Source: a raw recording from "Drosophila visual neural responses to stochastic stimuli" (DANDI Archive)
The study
The authors altered ion channel expression in single cell types of the fly motion-detection circuit to ask how input timing sets the speed tuning of the direction-selective T4 (light edges) and T5 (dark edges) neurons.

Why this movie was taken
It is one of many recordings, not chosen for what it shows. Going by its label (T4T5_GC6f_TNT), this female is a genetic control carrying a tetanus toxin transgene with no target cell type. T4 and T5 in the optic lobe of the living fly express GCaMP6f (brighter when calcium rises), imaged by two-photon at 930 nm. Left: fluorescence, fixed contrast. Right: dF/F against each pixel's 25th percentile in this clip, -56.6% (black) to +472.0% (white). Visual stimuli were used in the session, but what was shown here, and when, is not stored. The clip covers the first 780 of 12762 raw frames, 4 averaged per frame (about 0.31 s), 0 to 59.69 s at the stated 13 Hz (the series header says 3 Hz, taken as an error). Smoothed by 1 px; scale unknown; may be rotated or mirrored. Stored frames appear already motion-corrected, so black margins and jumps can occur; 34 shifted raw frames were moved back. Stripes or uniform flicker are probably stray stimulus light.

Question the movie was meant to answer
How does calcium in T4 and T5 neurons behave over time in a control fly during a visual-stimulus session?

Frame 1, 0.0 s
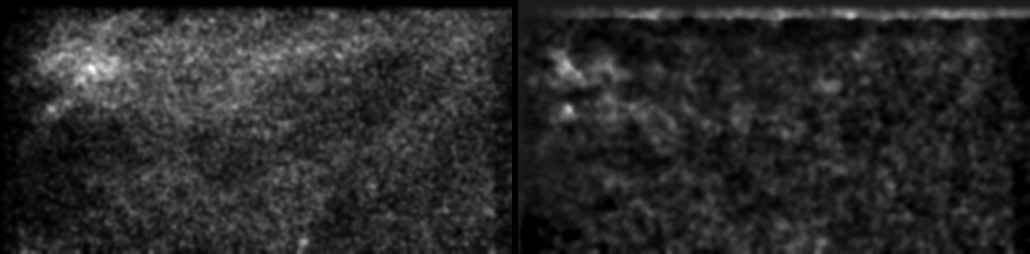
T4 and T5 are the first direction-selective neurons in the fly's motion pathway. From other work, T4 dendrites in the medulla compare light-edge signals from neighbouring points in visual space, T5 dendrites in the lobula do the same for dark edges, and their inputs differ in speed and sign. Motion in the preferred direction depolarizes the cell, calcium enters, and GCaMP6f brightens. The axons of both types end in four lobula plate layers, one per cardinal direction (PMC5582866). The study asks how input timing sets preferred speed. Here the tetanus toxin transgene, which would block vesicle release by cleaving synaptobrevin, has no driver, so transmission should be intact.

At the start, the labelled neuropil is near its resting calcium level: fluorescence is dim and diffuse in broad, oblique bands, probably layers of T4/T5 processes, and the close-up shows only noise-like fluctuation. One cluster of processes at the end of the upper band is brighter than the rest and also appears raised in dF/F. The tissue is slightly displaced and blurred at this moment, however, and with the cluster lined up on its own resting image its signal is within about 2% of baseline. Its brightness is therefore better read as dense indicator or high resting calcium than as a response. The bright strip along the tissue-image border is a motion-correction edge, not activity.

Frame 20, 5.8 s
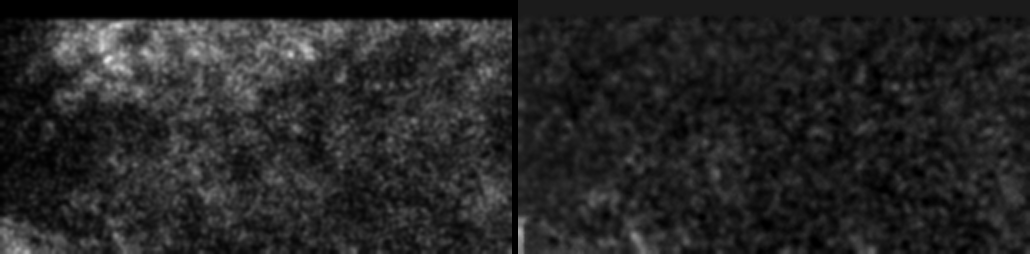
The T4/T5 processes stay mostly near resting calcium, with one clear local exception. Between 0.6 and 1.2 s, a small elongated patch of neuropil below the upper band brightens by about 50% in both fluorescence and dF/F, then is back at background by 1.5 s. A brief calcium rise in a few neighbouring processes would look like this, since T4/T5 are retinotopic and a local stimulus reaches only some of them. Spontaneous activity is also possible. The tissue is settling at this time, but it moves only slightly from 0.6 s on, and the cluster and upper band do not brighten with the patch, so displacement is a poor explanation.

The bright cluster keeps its fluorescence while its dF/F falls to background once the tissue settles, as expected of dense, indicator-filled processes or a high resting level.

From about 3.7 s, signal rises by roughly 20 to 30% at the lower corner and the border beside it. The neuropil holds its position in the plane, so sideways drift explains this poorly. A weak calcium rise in border processes or a small change of depth remain possible.

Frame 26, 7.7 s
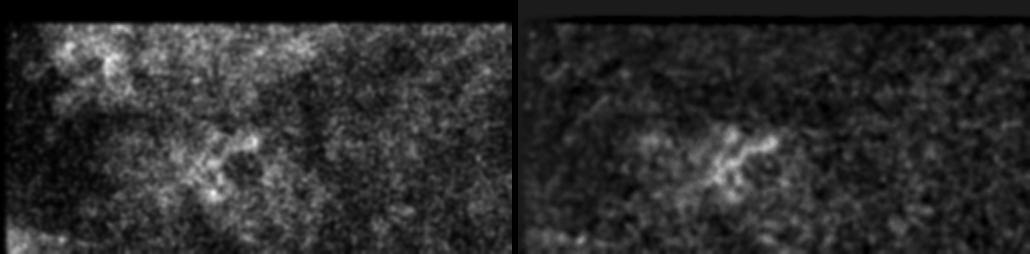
T4/T5 processes in the neuropil below the upper band now show a series of local calcium rises, the clearest activity so far. A diffuse patch brightens at about 6.5 s. At 7.1 s a neighbouring group, partly ring-shaped, lights up nearer the lower border, then dims by 7.4 s as the first region strengthens again. By 7.7 s that region contains a bright, branched process in both fluorescence and dF/F. Calcium is probably filling existing neurites of one or a few cells; growth would be far slower.

The upper band stays near its baseline, which argues against stray light or a general gain in brightness. Different retinotopic neighbours active at different moments would fit a patterned or moving stimulus, but spontaneous activity is possible, and this order alone does not establish direction selectivity. The tissue also shifts slightly at 7.7 s, so a process entering the focal plane may sharpen the branch, though the earlier brightening there favours calcium.

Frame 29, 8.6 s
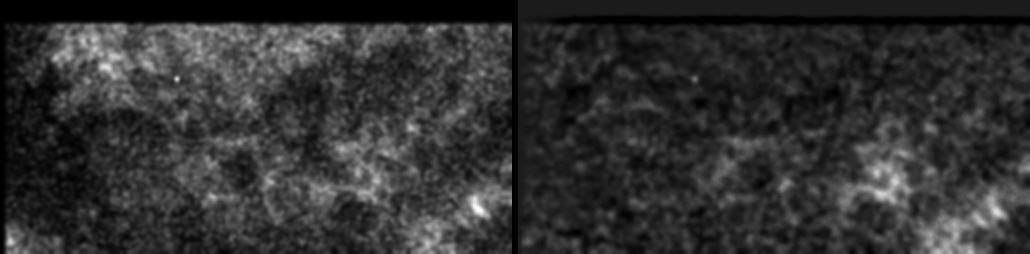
Calcium activity moves on to new groups of T4/T5 processes as the earlier group recovers. The branched process dims steadily, from about +160% at 7.7 s to about +60% at 8.6 s, so it halves in roughly 0.6 s, a decline that fits calcium clearance plus GCaMP6f decay. Meanwhile a neighbouring patch farther along the neuropil, moderately raised at 8.0 s, brightens sharply by 8.3 s in both fluorescence and dF/F, to about three times its resting level. As it begins to dim at 8.6 s, a third region beyond it, along the lower border and already faint at 8.3 s, becomes strong.

The upper band keeps its position and baseline, so whole-tissue displacement or stray light explains this poorly. The overlapping, one-way sequence strengthens the idea of a stimulus edge crossing the retinotopic map, probably exciting successive columns, though separately timed local stimuli or spontaneous activity remain possible. Because T4/T5 synapse onto other cells rather than relaying along a chain, a wave passed from neighbour to neighbour is less likely. The order still cannot show direction selectivity, or separate T4 from T5.

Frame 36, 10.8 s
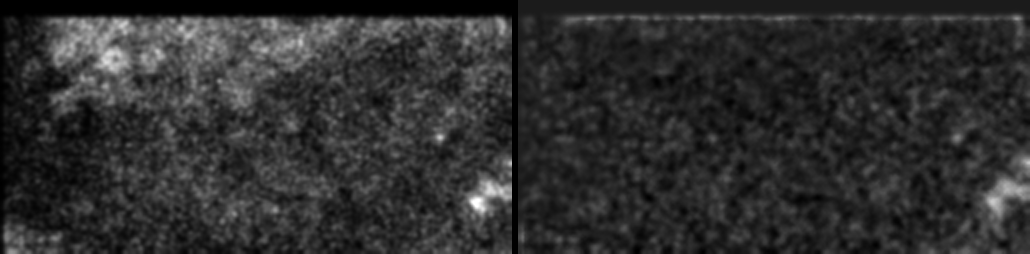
The wave of calcium activity has reached the end of the visible neuropil, and the T4/T5 processes behind it are returning to rest. The patch that peaked at 8.3 s falls to half by about 9.2 s and keeps a weak tail, still about 50% above baseline at 10.5 s. The region beyond it, at the field edge, is strongest around 8.9 to 9.5 s. No new group follows, as expected if a moving edge has passed this part of the retinotopic map, though spontaneous activity is not excluded.

This last region decays more slowly: it remains at about half its peak or more until 10.8 s, roughly two seconds, whereas the earlier groups halved within about 0.6 to 0.9 s. Sustained or repeated drive, or slower calcium clearance, could explain this. Its dip at 10.2 s and partial rebound coincide with a small change in tissue position, so they are not good evidence of a second response, and displacement may contribute a little to the persistence.

A small spot, possibly a single varicosity or a neurite in cross-section, also brightens at 8.9 s and slowly weakens.

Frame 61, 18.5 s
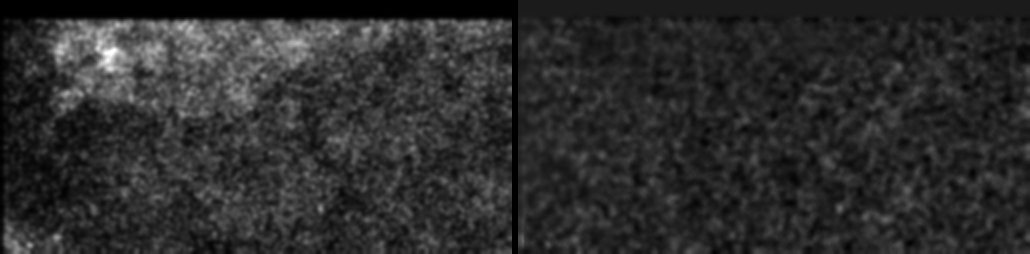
A second wave of calcium activity crosses the T4/T5 neuropil toward the field edge, and then the tissue rests. As the persistent group at the field edge returns to baseline, processes in the lower corner and at the lower border light up at 11.1 s, on the side away from the edge. A compact spot, probably a varicosity, follows at 11.4 to 11.7 s, then a ring of processes below the upper band at 12.0 s, an elongated group beyond it at 12.3 s, and weaker neighbours still nearer the edge at 12.6 to 12.9 s. The activity covers about 40% of the field width in 1.8 s, and each group is active for only about 0.3 to 0.6 s. The ring's dark centre probably marks an unlabelled or inactive profile surrounded by active neurites.

This is the same direction as the 6.5 to 9.8 s sequence, with narrower and weaker groups. A second edge crossing the same part of the retinotopic map would explain it, and the contrast or type of edge may differ. The upper band and bright cluster stay at baseline, so displacement is a poor explanation.

From 13.2 to 18.5 s no clear response appears. The bright cluster's steady fluorescence with flat dF/F supports dense indicator or high resting calcium.

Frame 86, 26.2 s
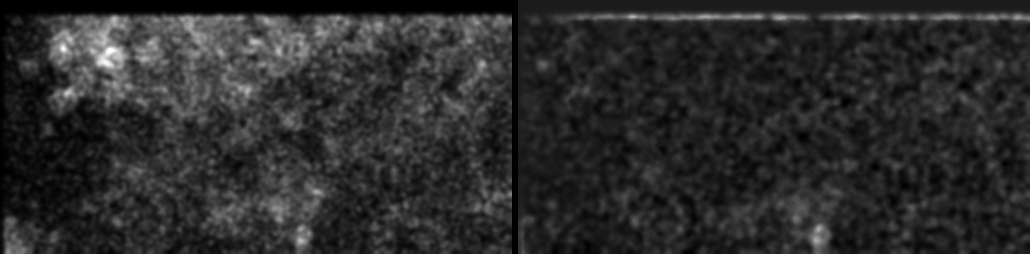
The T4/T5 neuropil rests until about 23 s, then a third and weaker wave of calcium activity moves toward the field edge. It begins as a faint patch on the side away from the edge at 23.1 to 23.4 s. At 23.7 s one patch just below the upper band and another near the lower border are raised in fluorescence and dF/F. By 24.3 to 24.6 s these have faded and neighbours farther toward the edge are active. The same direction as at 6.5 to 9.8 and 11.1 to 12.9 s fits an edge once more exciting successive retinotopic columns. As this wave passes, the faint background in the least labelled parts of the field falls, whereas it rose around the second wave. If this is stray stimulus light, the second edge was probably light and this one dark, favouring T4 and then T5.

The wave leaves one place active: a diffuse patch with a compact spot at the lower border, first bright at 24.6 s, weaker at 25.2 s, and strongest at about 25.8 to 26.2 s. The spot may be a varicosity or a neurite in cross-section. Renewed drive would explain the second rise, and movement into focus could contribute. The upper band stays at baseline.

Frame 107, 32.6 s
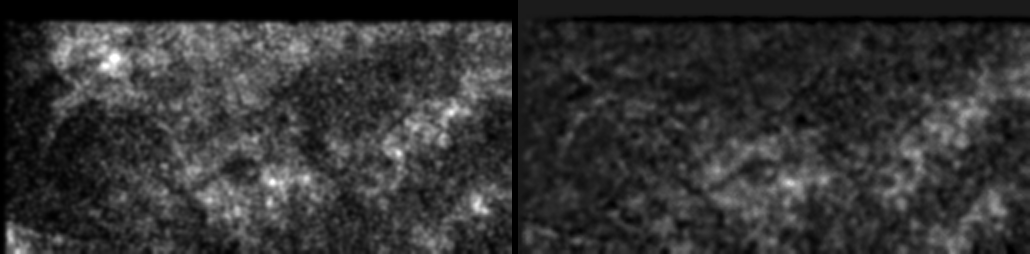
The T4/T5 neuropil moves from small, separate calcium events to a broad rise across several bands. Faint activity reaches the field edge at 26.5 to 26.8 s. After a quiet moment at 27.1 to 27.7 s, a patch of processes below the upper band is weakly active from 28.0 s, while two groups at the field edge rise together at 28.6 to 29.2 s. The patch reaches about +80% at 30.5 s and fades. Compact groups between it and the edge are active at 31.1 to 32.0 s. Separated sites with no consistent order fit local drive at different retinotopic positions, or spontaneous activity.

At 32.0 to 32.3 s the patch returns more strongly, at about +120%, and spreads. By 32.6 s its neighbours and two oblique bands toward the field edge are active in fluorescence and dF/F, with darker gaps between them. The same patch, neighbours and edge region lit up in the same order at 7.7 to 8.9 s, about 24.6 s earlier, so a repeated stimulus is more likely than spontaneous activity. The upper band and cluster stay near baseline and the tissue moves only slightly, so a gain change, stray light or displacement explains little. Many neighbouring columns responding within selected layers would fit broad motion or a moving edge, but the layers are not identified.

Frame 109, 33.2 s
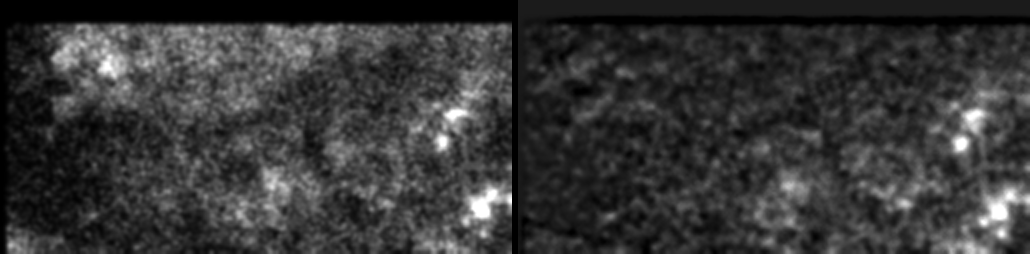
Calcium activity in T4/T5 reaches its greatest extent and strength so far and concentrates toward the field edge. By 32.9 s a group in each of the two oblique bands there brightens sharply in fluorescence and dF/F, to about three times rest. At 33.2 s the first has resolved into two spots, while the other stays strong. The spots are probably varicosities or neurite cross-sections of a few strongly driven cells. A shared stimulus reaching separate cells would explain their near-simultaneous onset.

The active neuropil does not shrink as these groups brighten. The patch below the upper band fades, from about +120% at 32.3 s to +30% at 33.2 s, but its neighbours on the edge side remain at about +110 to 130%. Activity has therefore moved toward the edge while overlapping in time, as a fast edge or broad motion crossing the retinotopic map would produce. The upper band and bright cluster remain within about 10% of baseline and the tissue is displaced by only a small amount, so calcium is the better explanation for the spots and for the broad rise. Small depth changes may still sharpen them.

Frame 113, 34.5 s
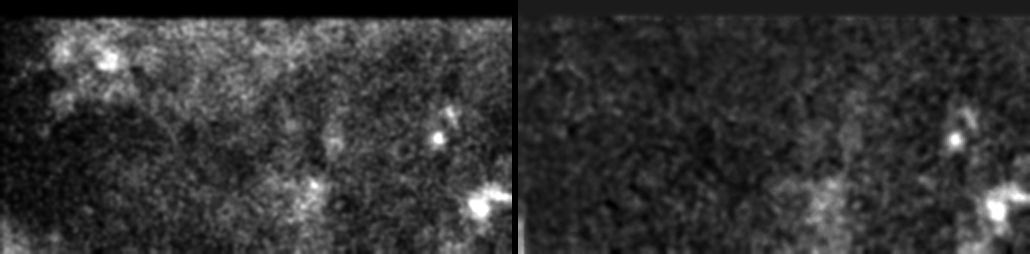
Two kinds of T4/T5 signal now coexist: brief events that pass between neighbouring processes, and a sustained one near the field edge. As the earlier activity in the middle of the neuropil fades, processes between it and the edge rise at 33.8 s. By 34.2 s they form a bright elongated profile with a ring at one end, while a short streak appears at the lower border below it. By 34.5 s the profile has mostly dimmed and a patch nearer that border, slightly farther from the field edge, is rising instead. Successive retinotopic neighbours driven by a pattern would fit, as would spontaneous activity. The fall within about 0.3 s is quick for GCaMP6f, so a small focus shift may contribute.

The edge groups stay active throughout. The one at the lower border holds about +200 to 220% from 33.2 to 34.5 s without a real dip in its mean signal, although the brightness within it becomes more spread at 33.8 s. The pair of spots declines slowly, one outlasting the other. Prolonged calcium entry is likely, since neither the cluster nor the upper band shows the displacement that would hold other processes in focus.

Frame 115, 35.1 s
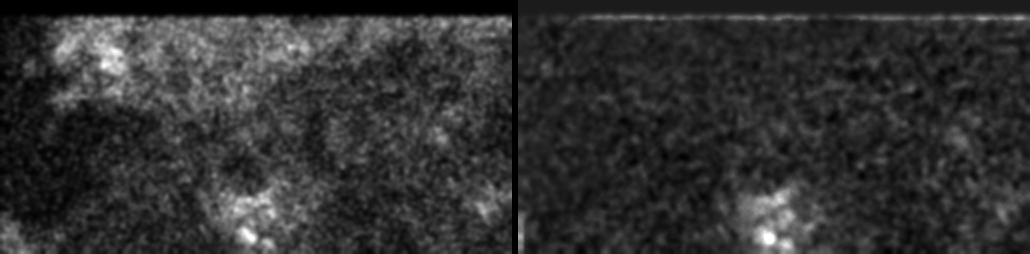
Calcium activity in T4/T5 now travels away from the field edge, opposite to the waves at 6.5 to 9.8, 11.1 to 12.9 and 23.1 to 24.6 s. As the patch near the lower border weakens, a cluster of compact spots, probably varicosities or neurite cross-sections, lights up beside it at 34.8 s on the side away from the edge. By 35.1 s the activity has moved farther that way, with the strongest spot at the lower border. Following the elongated profile at 34.2 s, this orderly progression fits a stimulus edge crossing the retinotopic map in reverse. It would probably recruit T4/T5 subtypes with the opposite preferred direction, but subtypes and layers are not identified. The faint background in the least labelled tissue is rising again, as it did around the 11.1 to 12.9 s wave; if that is stray stimulus light, this is probably a light edge and T4 the main responder.

The sustained edge groups decline together, from about +100 to 220% at 34.5 s to about +40 to 60% at 35.1 s, after roughly two seconds of activity. Loss of drive followed by calcium clearance would explain this, since the tissue moves little. The upper band remains near baseline.

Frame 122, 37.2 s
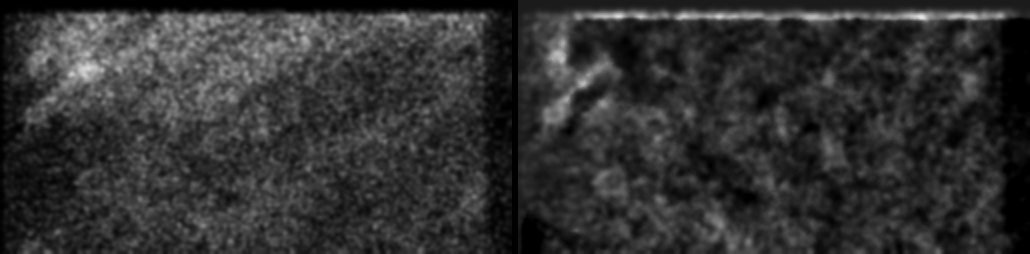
The reverse sweep of calcium activity in T4/T5 continues to the far side of the neuropil, then dies out. By 35.4 s the strongest signal is a compact spot with a short tail, farther from the field edge than the 35.1 s group, probably a varicosity and its neurite. It dims at 35.7 s and is gone by 36.3 s, as expected when drive ends, calcium is cleared and GCaMP6f decays. At 36.0 s a patch still farther along lights up together with a thin process in the lower corner, which rises by about 120%, and both fade by 36.6 s. The tissue holds its position, and this corner was among the first places active at the start of the 11.1 s wave, so the thin process is better read as the last responder of the reverse sweep than as drifting tissue. From 34.2 to 36.0 s the activity crosses more than half of the field width. A stimulus edge leaving this part of the retinotopic map fits well, and independent spontaneous events would not easily keep this order. At 36.9 s the neuropil is near rest.

The widespread dF/F rise at 37.2 s is probably brain movement: the bright cluster is displaced, flanked by paired light and dark edges, while fluorescence shows no matching bright groups.

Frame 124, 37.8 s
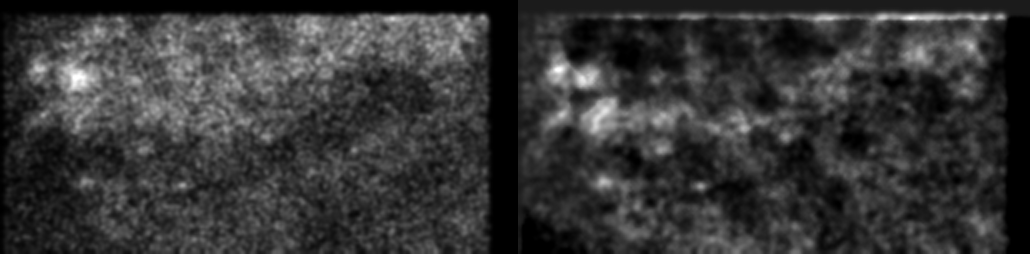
The brain is displaced for at least about 0.6 s, from 37.2 to 37.8 s, so most of the change is T4/T5 processes lying over a different part of the baseline rather than calcium entering cells. At 37.5 s the bright cluster becomes compact and rounded, with a second group of processes beside it. A dark, weakly labelled region also appears along the upper band's inner margin. dF/F rises in a strip along that margin while patches inside the band fall below baseline. Paired gains and losses that follow the anatomy fit displacement of unevenly labelled neuropil better than many cells responding together. With the tissue lined up again, the cluster changes by less than 10% and the upper band by about 20%, although a change of depth may add to this.

A compact spot below the band, perhaps a varicosity, is bright at 37.5 s and dimmer at 37.8 s while the larger pattern holds. That fall could be a brief calcium transient, but a small focus change would look the same. The cause of the movement is not visible; muscle contraction or the fly's own activity is possible.

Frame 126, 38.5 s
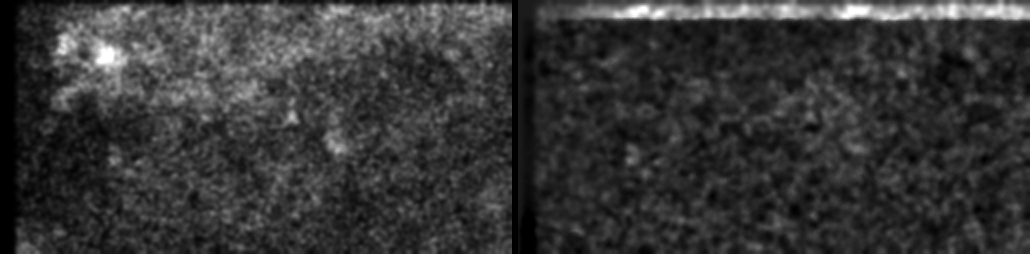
The brain returns to its usual place in the image within about 0.7 s, and T4/T5 calcium looks close to rest. Between 37.8 and 38.5 s the bright cluster, its neighbouring group and the upper band shift together. The strong dF/F along the band's inner margin weakens at 38.2 s and is nearly gone at 38.5 s, although the cluster and its neighbour remain bright in fluorescence. Calcium clearance would not move the anatomy, so the earlier pattern was mainly displacement.

The neighbouring group is therefore probably a standing, indicator-rich part of the neuropil, not one newly activated. Two small profiles below the band are less certain. They are distinct in fluorescence at 38.5 s, and the one nearer the field edge, at a site already active at 31.1 s, is about 70% brighter than its usual resting level. A brief calcium rise in a few neurites would fit, but the depth is still settling, so a passing change of focus could also show them. The compact spot that was dimming at 37.8 s is no longer distinct, which fits either calcium decay or loss of focus.

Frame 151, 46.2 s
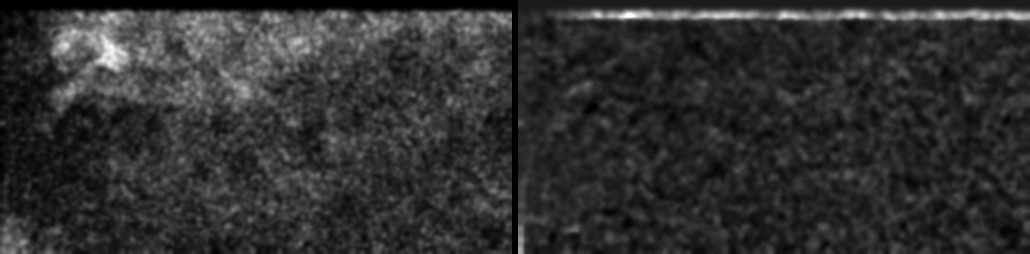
The T4/T5 neuropil stays near rest for almost eight seconds, and no group of processes shows a clear calcium rise in dF/F between 39.7 and 46.2 s. A similar rest from 13.2 to about 22 s followed the second wave, so silence returns at the same stage of a repeating sequence. In both rests the faint background in the least labelled tissue is at its highest. If that is stray stimulus light, the fly is probably looking at a bright, static screen, which gives motion detectors little to signal. Motion outside these cells' receptive fields or in their non-preferred direction is also possible. Inhibition by null-direction motion would be hard to see, because GCaMP6f reports falls below a low resting calcium poorly.

The bright cluster and its neighbouring group keep their fluorescence with flat dF/F, which supports standing, indicator-rich processes. The two small profiles below the upper band are largely lost by 39.7 s, as a weak calcium signal decays or as they leave focus. One faint spot near the same place at 40.9 s slightly favours focus. The small dF/F rise in the lower corner is probably slow drift or background light.

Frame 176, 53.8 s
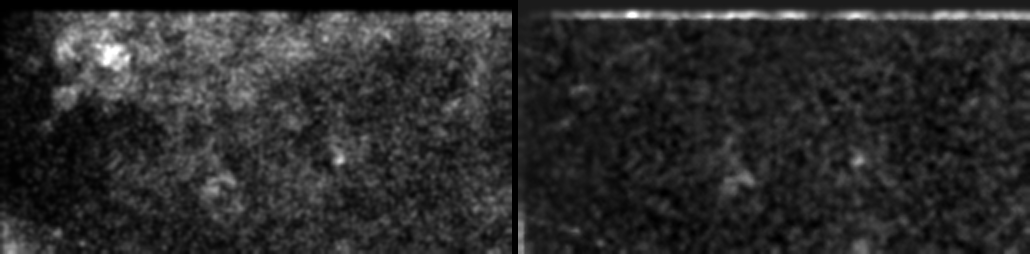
The T4/T5 neuropil leaves its long rest with a wave of calcium activity that again travels away from the field edge. At 46.5 to 46.8 s a patch and a short neurite at the lower border rise in fluorescence and dF/F, strongest at 47.1 s. At 47.4 to 47.7 s neighbouring processes farther from the edge take over, and by 48.3 s only a small spot farther still is active. The bright cluster barely moves, so displacement is a poor explanation. The order matches the 34.2 to 36.0 s sweep and reverses the weak wave of 23.1 to 24.6 s, about 24 s earlier. The faint background falls, as it did then, so this is probably a dark edge returning the other way, with T5 favoured.

The lower-border neurite then becomes active again from 48.9 to 50.8 s, as it stayed active after the 24 s wave. At 50.5 to 50.8 s processes at the field edge flash briefly. After a quiet moment at 51.4 to 52.3 s, a patch below the upper band rises at 52.6 s, with a weak group near the edge, and is strongest at 53.2 s. It occupies the place that was active at 28.0 to 30.5 s. By 53.8 s it persists as an arc, and two compact spots have appeared, one at a site active at 31.1 s. Renewed drive of the same receptive fields explains these repeats better than unrelated spontaneous firing.

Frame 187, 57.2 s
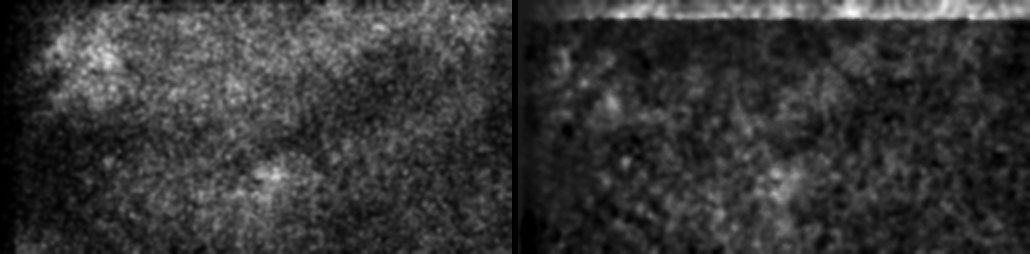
One group of T4/T5 processes below the upper band stays active until 56.9 s, about four seconds after it began at 52.6 s, the longest response in this part of the neuropil so far. The arc holds about +50% at 53.8 to 54.5 s, then by 54.8 to 55.1 s calcium lights up a larger branched set of neurites around it, up to about +150%. It fades through 56.0 s and partly recovers at 56.6 s, as repeated drive to the same retinotopic position would produce. The compact spot nearer the field edge and a patch at the lower border also dip at 54.5 s and return at 55.1 s. A shared rhythmic stimulus could do this, but so could a small focus change. The spot is gone by 55.7 to 56.0 s while the branched group continues, so the sites are at least partly independent.

At 57.2 s the brain moves: the bright cluster blurs and dF/F turns mottled throughout. The active patch also lies nearer the field edge, and since the cluster is hardly displaced sideways, the change is mainly a new neighbouring group becoming active as the first one falls. The same hand-over opened the broad waves at 7.7 and 32.3 s, the last about 24.6 s before, so another wave toward the edge is probably beginning, though the movement makes this frame weak evidence.

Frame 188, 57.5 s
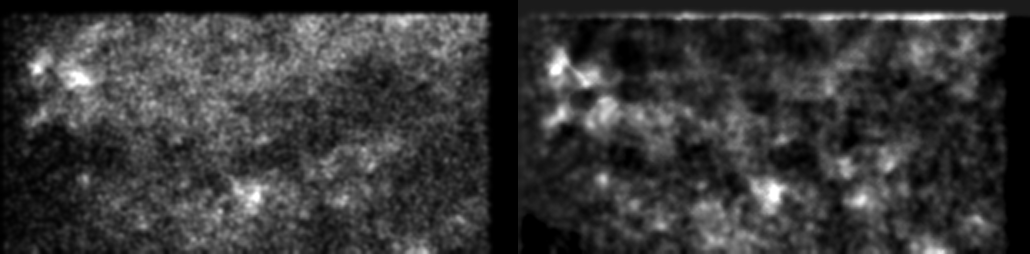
A broad calcium rise spreads through the lower T4/T5 neuropil while the brain is displaced, so real activity and movement have to be separated. The bright cluster and the active patch below the upper band move the same way, and empty margins open along two borders, as expected if the tissue shifts as a unit. The patch is therefore probably the same group of processes as at 57.2 s. With the tissue lined up, it still rises, from about +120 to +170%, and a neighbour toward the field edge goes from about +50 to +130%. These are calcium responses more likely than processes shifted over a dim baseline, although a new depth may sharpen them.

The cluster is different. It resolves into several profiles around a dark gap, probably indicator-rich neurites beside an unlabelled space, and its high dF/F almost disappears, to under 10%, when displacement is taken into account. The strip along the upper band's inner margin is largely displacement too.

The order, from the patch to its edge-side neighbours and the lower border, is the one seen at 7.7 to 8.9 and 32.3 to 32.9 s, and fits a stimulus edge or broad motion crossing the retinotopic map again.

